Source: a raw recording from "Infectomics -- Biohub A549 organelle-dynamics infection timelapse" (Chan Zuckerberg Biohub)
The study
Live human A549 lung adenocarcinoma cells carrying fluorescent reporters are filmed in 3D over time on the Mantis label-free and light-sheet microscope, under three conditions: uninfected (well B2), dengue virus at MOI 5 (B3) and Zika virus at MOI 5 (B4), with 81 fields each.

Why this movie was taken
It is one of the Zika fields (well B4), collected as part of a systematic imaging set on organelle dynamics during infection; it was not chosen for what it shows and may be uneventful. Left panel: fluorescence, green = CAAX-mScarlet (plasma membrane), magenta = H2B-IFP (nucleus). Right panel: label-free phase of the same field, one plane. No channel reports which cells are infected. There are 11 frames, 120 min apart, from 5 h to 25 h after infection (taking the archive's 'hours post perturbation' as the first frame), at 0.260 µm per pixel. Fluorescence is a projection that may not span the cells' whole depth, shown with gamma 0.7 and fixed contrast; the brightest parts can saturate. Bleaching, drift and focus are uncorrected. Fields of one well can overlap, so they are not independent replicates.

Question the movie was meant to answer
In a well given Zika virus, what, if anything, changes in cell shape, plasma membrane, nuclei, cell number and phase texture between 5 and 25 h, and does it differ from uninfected wells?

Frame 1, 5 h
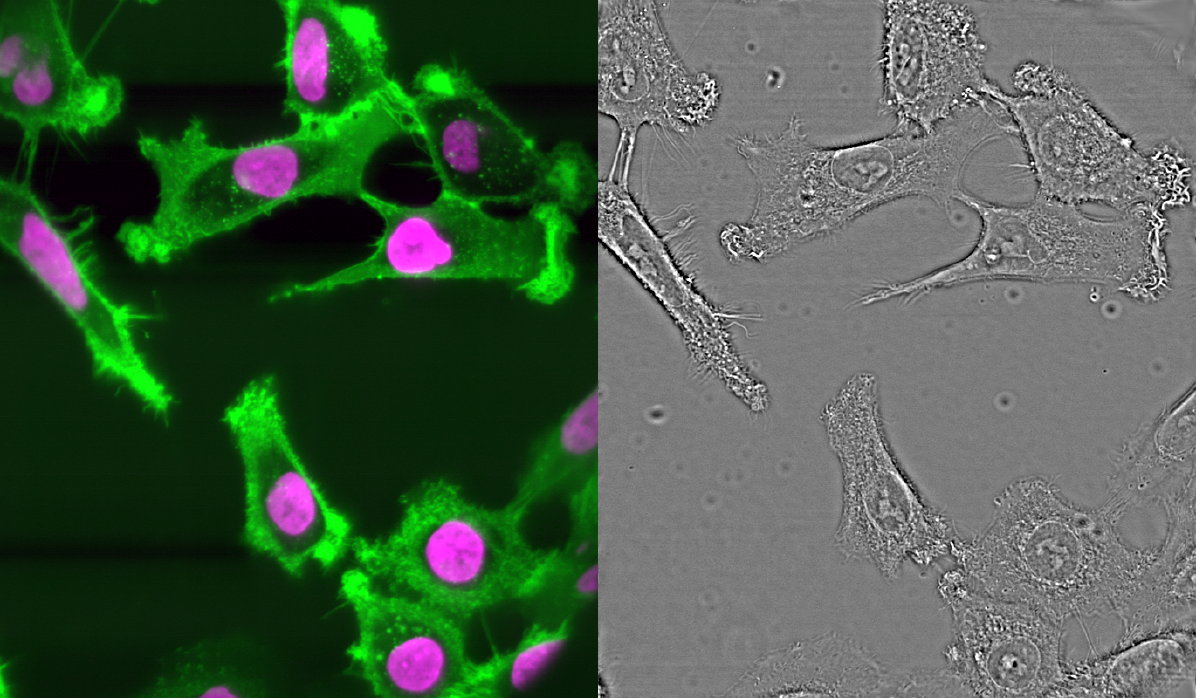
These are A549 lung adenocarcinoma cells, epithelial in origin but sparse enough here to crawl as individuals or in loosely touching groups. CAAX-mScarlet is anchored in the inner leaflet by its lipid tail, so it outlines the plasma membrane and its folds; H2B-IFP is built into chromatin. Zika virus is known from other work to enter by endocytosis and copy its RNA in remodelled ER membranes near the nucleus, with new virus usually released from roughly 12 to 24 h. The movie spans that window, asking whether shape, membrane, nuclei or cytoplasmic texture changes. At MOI 5 most cells should have met virus, but nothing here identifies an infected one.

At 5 h the cells look healthy and motile. Several are polarized, with dense membrane ruffles at one or both ends, and the central cell draws out a thin tapering tail that is probably retracting. Fine spikes along the elongated cell are filopodia or retraction fibres. Membrane-marker puncta inside some cells are probably endosomes, which are normal in uninfected cells too. The nuclei are in interphase, with nucleoli visible in phase; one is brighter and lobed, perhaps from higher DNA content or reporter expression. No cell is rounded for mitosis, visibly dying or heavily vacuolated.

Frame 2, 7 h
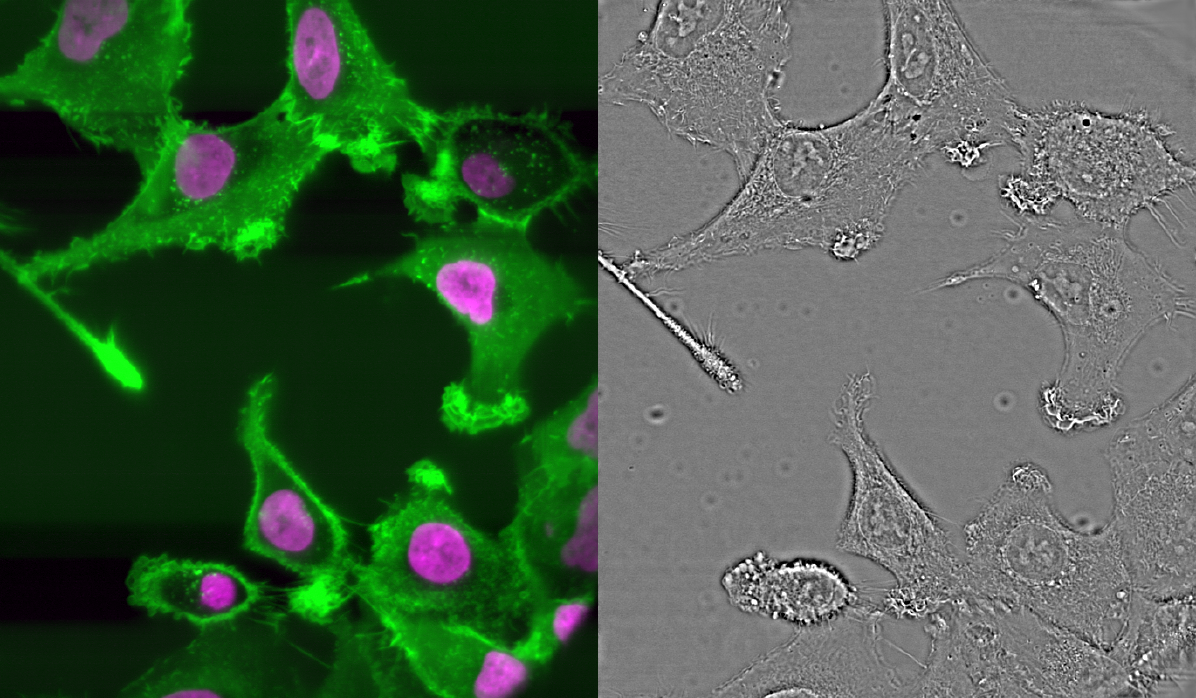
The cells are repolarizing and crawling, which means rebuilding actin-driven ruffles at new sites and pulling in old ends. The cell with the lobed nucleus has replaced its broad sideways front with a protrusion at right angles, capped by a dense ruffle. Its tail tip has drawn in by about 17 µm, supporting the earlier idea of retraction. The nearest cell below it, ruffled at both ends at 5 h, has narrowed one of them to a thin process whose tip still lies at the same place, while dense membrane stays near the other end. Whether the narrowed end is a rear or a resting front cannot be told from one interval. The elongated cell's nucleus has left the field, leaving a long, narrow process.

A compact, thick cell with a small nucleus now sits beside the lower group. It may have crawled in, shortened from a spread neighbour or come from a division, but two hours between frames hides its origin.

No nucleus is visibly condensed or fragmented and no large vacuoles have appeared. Ordinary motility explains these changes without invoking Zika.

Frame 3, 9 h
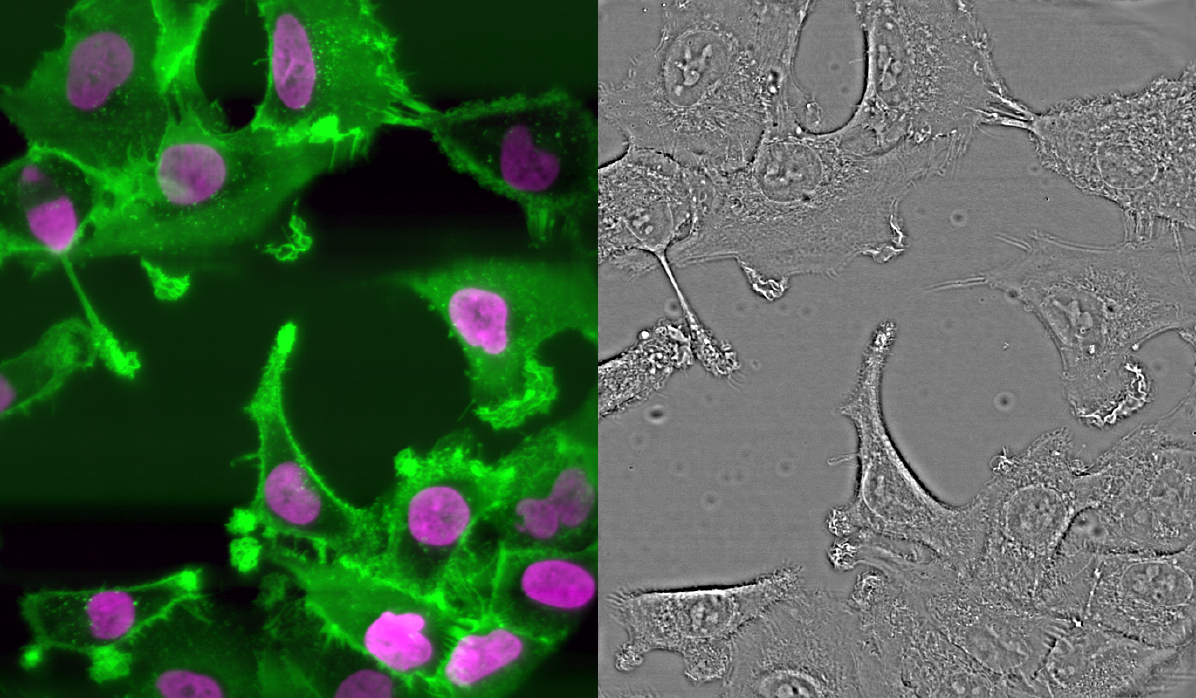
The cells keep crawling by extending, steering and partly replacing their protrusions. The central cell's thin process has advanced about 15 µm, its tip now packed with membrane, and its nucleus has moved about 7 µm the same way, so the narrowed end is protrusive rather than a retracting rear; both ends now look protrusive. The cell with the lobed nucleus has shifted its nucleus about 8 µm toward its ruffle. Above it, a neighbour has spread a thin lamella into the gap: phase shows it running continuously to the ruffles, which seem detached only because the fluorescence projection misses the thin sheet.

The compact cell has flattened and grown new ruffles, and its nucleus has moved about 28 µm, so its compact state was temporary. The elongated cell's body has probably returned, with its tail tip still anchored nearby.

More nuclei are visible, but cells entered from the edges and no mitotic figure appears. Several nuclei are lobed, as one was at 5 h, so this is not clearly a Zika effect.

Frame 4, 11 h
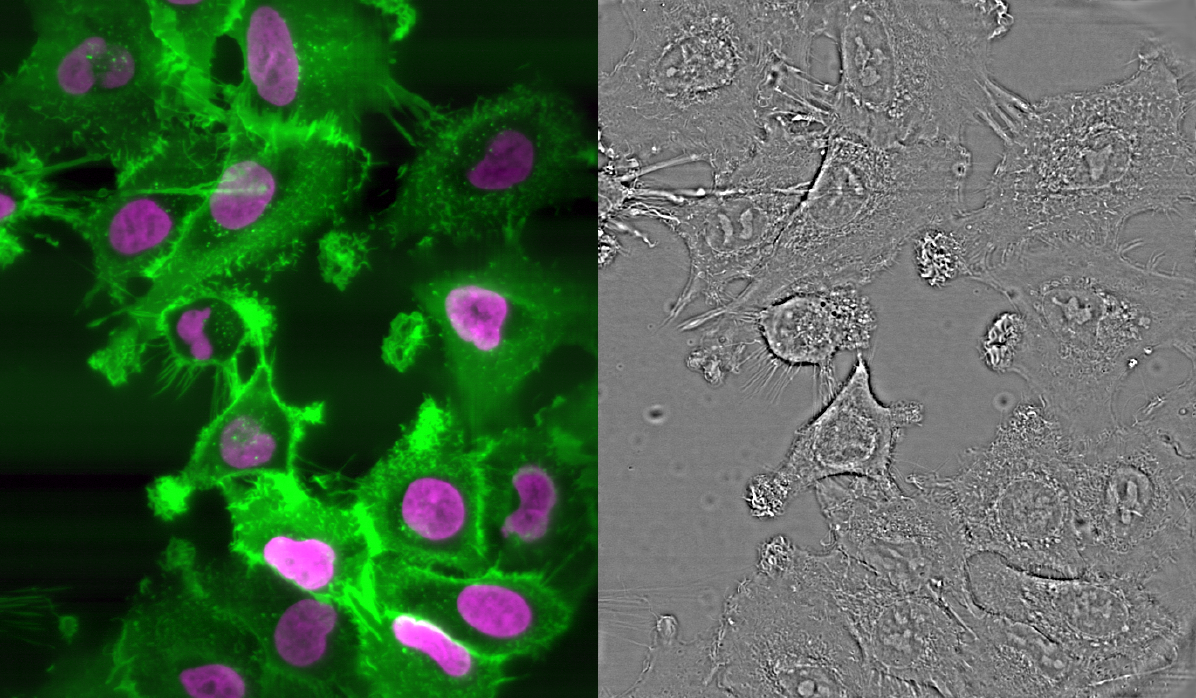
The cells are still crawling, and the central one is hauling its body forward: its nucleus has moved about 18 µm toward the long process while that process has shortened, supporting the 9 h view that this end leads. It now meets a newly arrived cell that has contracted into a compact dome. Fine fibres fanning from that cell's free edge are probably retraction fibres left as the edge withdrew; its kinked but uncondensed nucleus argues against mitosis. It probably came from the left, though which earlier cell it was is unclear. The cell with the lobed bright nucleus has swung its ruffling front sideways again.

The uppermost left nucleus, smooth and oval at 9 h, now looks deeply indented, with membrane-marker puncta in the hollow; the compact cell is similar. These puncta are probably clustered endosomes. Zika replication vesicles are known to gather on one side of the nucleus in A549 cells, mostly by 24 h (PMC13288479), and could probably press on it, but lobed nuclei were present at 5 h and indented nuclei also occur in uninfected wells. No cell is visibly dying.

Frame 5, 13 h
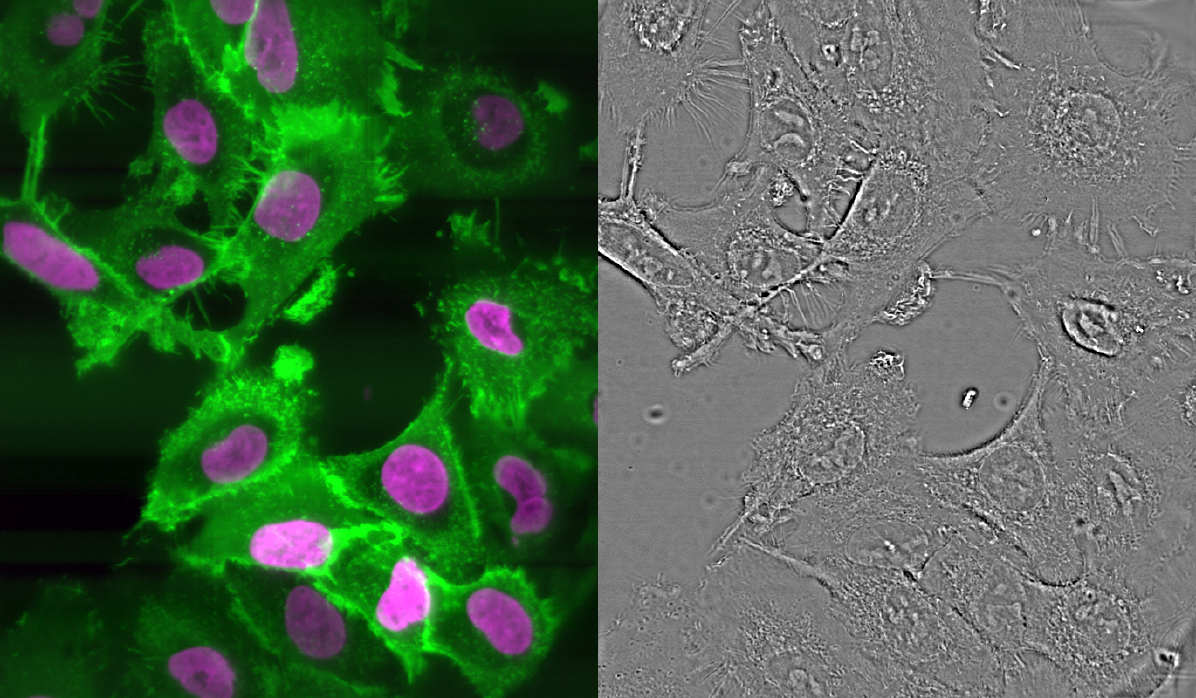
The central group is re-spreading and forming new contacts. The central cell, narrow and drawn-out at 11 h, has flattened into a broad sheet covered in short ruffles, so its earlier tension has probably eased; its nucleus, only 4 µm away, is still gently indented. The contracted dome cell is gone as such, with no debris or fragmented chromatin there, so it probably respread into the group above, although I cannot tell which nucleus is its own. No nucleus there is still sharply kinked, suggesting that its deformation came from contraction rather than lasting Zika remodelling. The uppermost left nucleus still looks bilobed, though the field edge cuts it.

The round-nucleus cell on the right of the lower group has replaced its ruffled front with a smooth concave edge, typical of contractile actin strung between adhesions.

The cell with the bright lobed nucleus has lost its side ruffle, and its nucleus is narrower and sharply outlined in phase. Contraction, early chromatin condensation or early injury could each explain this; the next frame should help.

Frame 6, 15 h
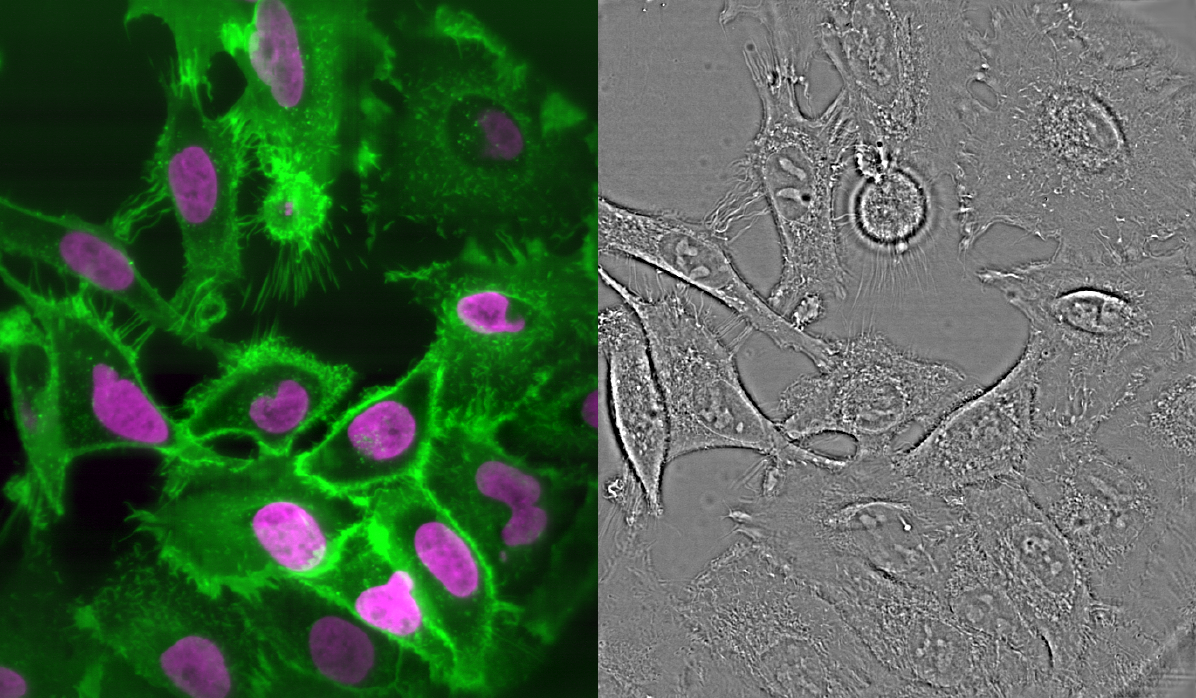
One cell of the upper group has rounded up, pulling its spread body into a ball about 16 µm across. It sits where the smooth round nucleus lay at 13 h, so it is probably that cell. Retraction fibres radiate from it, marking former adhesions. This fits mitotic rounding, but only a tiny H2B-IFP fragment shows: the chromosomes may lie above the projected depth, or the chromatin may be collapsing in a dying cell. Later daughters or debris should help decide.

The cell with the bright lobed nucleus has neither divided nor died visibly; its hooked nucleus makes contraction or persistent deformation likelier than mitotic condensation.

The central cell's nucleus has moved about 17 µm and gained a deep notch with membrane-marker puncta in it, weakening my 13 h argument against lasting remodelling. Perinuclear Zika replication could press it inward, but so could ordinary organelle crowding.

The left cells have rearranged, with concave contractile edges between their anchors; their identities are uncertain across two hours.

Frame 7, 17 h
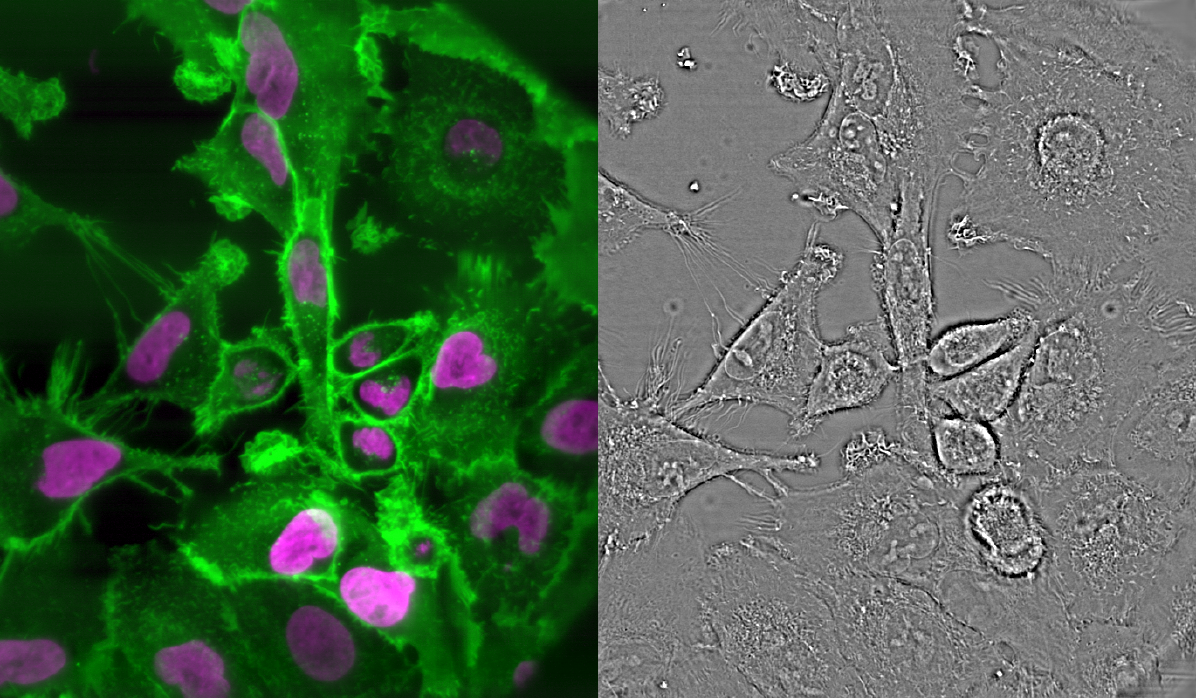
Cell division now looks more likely than death for the cell rounded at 15 h. Its site holds no obvious corpse, and four compact cells with small, patchy nuclei have appeared: three clustered beside the cell with the bright lobed nucleus and a fourth across a newly elongated neighbour. Their size and smooth borders suit young daughters re-forming nuclei. They probably come from two divisions. Two carry strong H2B-IFP and lie near where a taut cell with a large, bright round nucleus sat at 15 h; its nucleus is gone and each of theirs is less than half its area. The two dimmer ones may descend from the rounded cell. In an uninfected field, a rounded cell showing only the same tiny H2B-IFP spot was replaced two hours later by two small-nucleus cells. Chromosome separation was not captured here, so parentage remains inferred.

Another cell has rounded below the cluster, near where a spread cell's bright oval nucleus lay. Again only a small H2B-IFP spot shows, perhaps because most chromatin lies outside the projection. Its rough, elongated outline could be late mitosis, contraction or early death.

The cell with the bright lobed nucleus remains well spread, arguing against mitosis or injury there. To its lower right, a lobed nucleus is now horseshoe-shaped around granular cytoplasm. A perinuclear Zika factory could do this, but so could ordinary organelle crowding.

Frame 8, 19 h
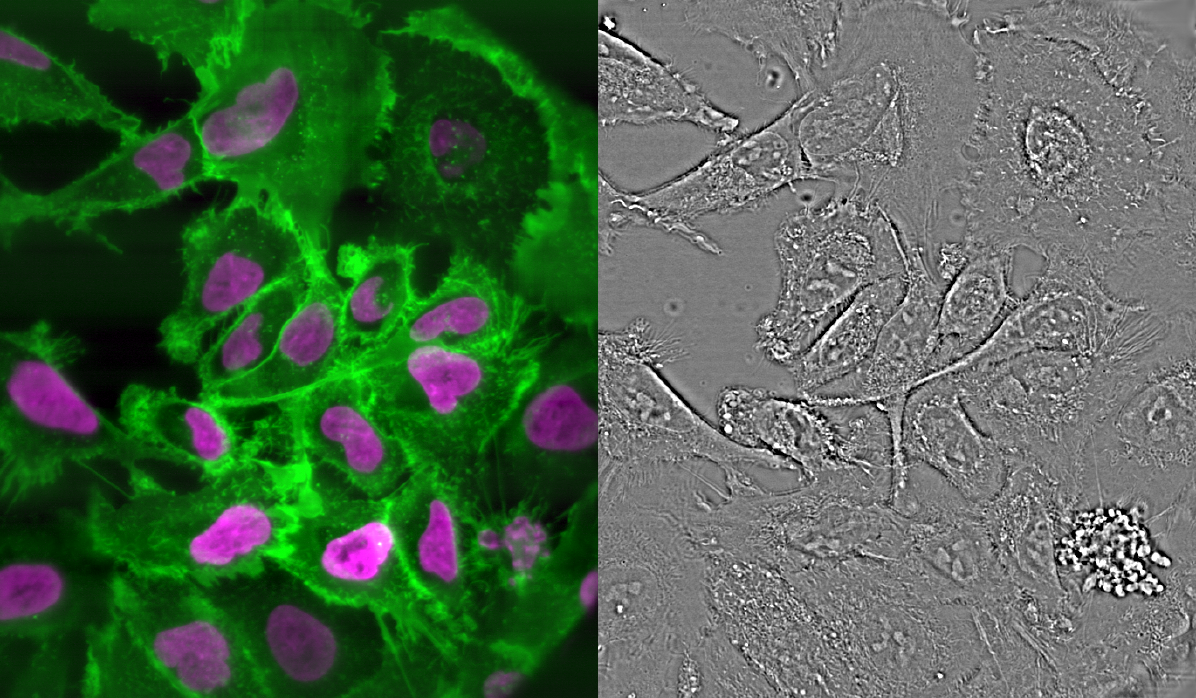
One cell has died by fragmentation, the first clear death here: it is now a cluster of refractile, bleb-like bodies about 22–30 µm across, with H2B-IFP split into several clumps. Broken chromatin packaged in blebs fits apoptosis, which Zika can trigger, but uninfected cultures can lose cells this way too. It lies about 7 µm from where the horseshoe nucleus was at 17 h, and that nucleus is gone, making its cell the likeliest victim. The remnants are dim like that nucleus. The rounded cell, about 28 µm away, is a weaker candidate: a spread cell with a narrow, intact, strongly H2B-IFP-labelled nucleus now sits near its old site, so it probably re-spread or divided.

The compact cells around the elongated neighbour appear to have flattened and joined a tighter group. Their nuclei look larger and more evenly labelled, as expected of daughters re-entering interphase, though individual tracking is uncertain. One crescent-shaped nucleus among them wraps around membrane-marker puncta; a young nucleus re-forming beside its centrosome and endosomes could take this shape without any virus.

In the large upper-right cell, the round nucleus has become angular amid granular cytoplasm: possibly stress, organelle crowding or viral remodelling.

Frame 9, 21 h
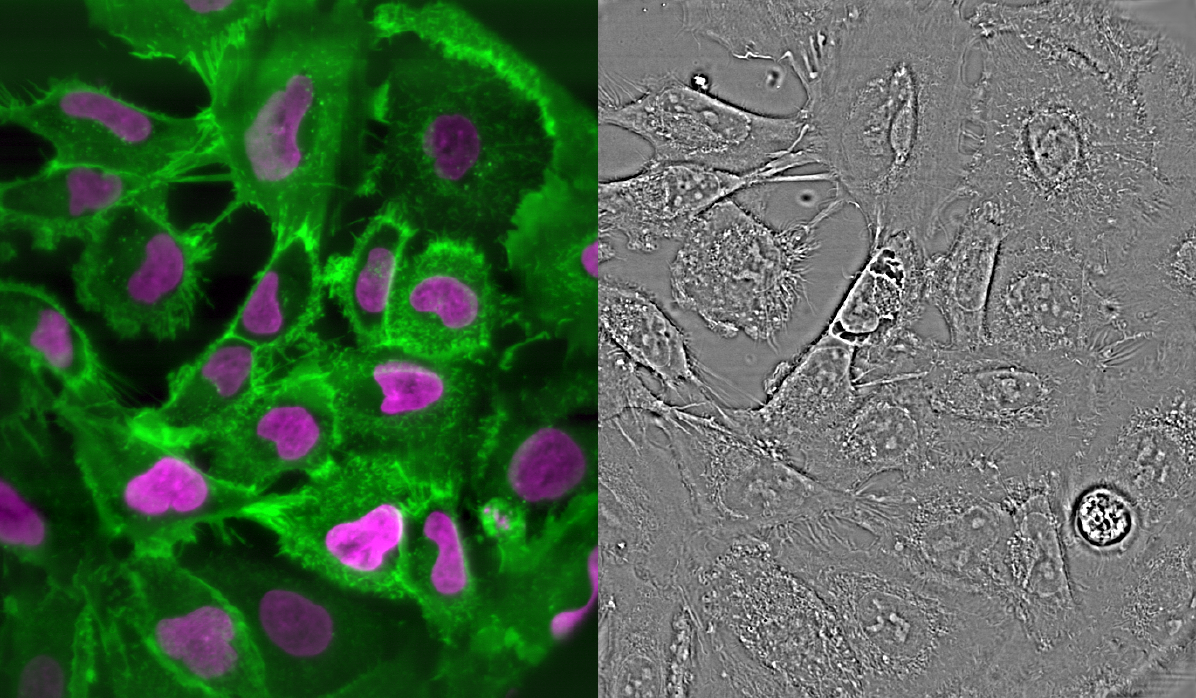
The dead cell's remains have collapsed or been partly cleared: the cluster of blebs is now one smooth, refractile sphere about 15 µm across with granular contents, strong membrane marker and only small scraps of H2B-IFP. Late apoptotic remains often swell as their membranes fail, so this is probably secondary necrosis. The neighbours keep intact nuclei, and no second death is evident.

The living cells are still remodelling their contacts. The tight group has loosened, and its upper-left member has probably crawled about 20 µm away and spread, with short fibres fringing its edge. Two remaining cells share a taut border along the gap. The upper one has a teardrop nucleus and, in phase, strongly refractile pockets at both ends of the cell. Thickening or shrinkage under contraction could produce them. Zika-induced vacuoles are also possible: they swell from the ER (PMC6971992), which CAAX-mScarlet does not outline, so the membrane channel cannot exclude them.

The large upper-right cell's nucleus is rounder again, so its angular shape at 19 h was temporary, weakening the suggestion of lasting stress or viral remodelling.

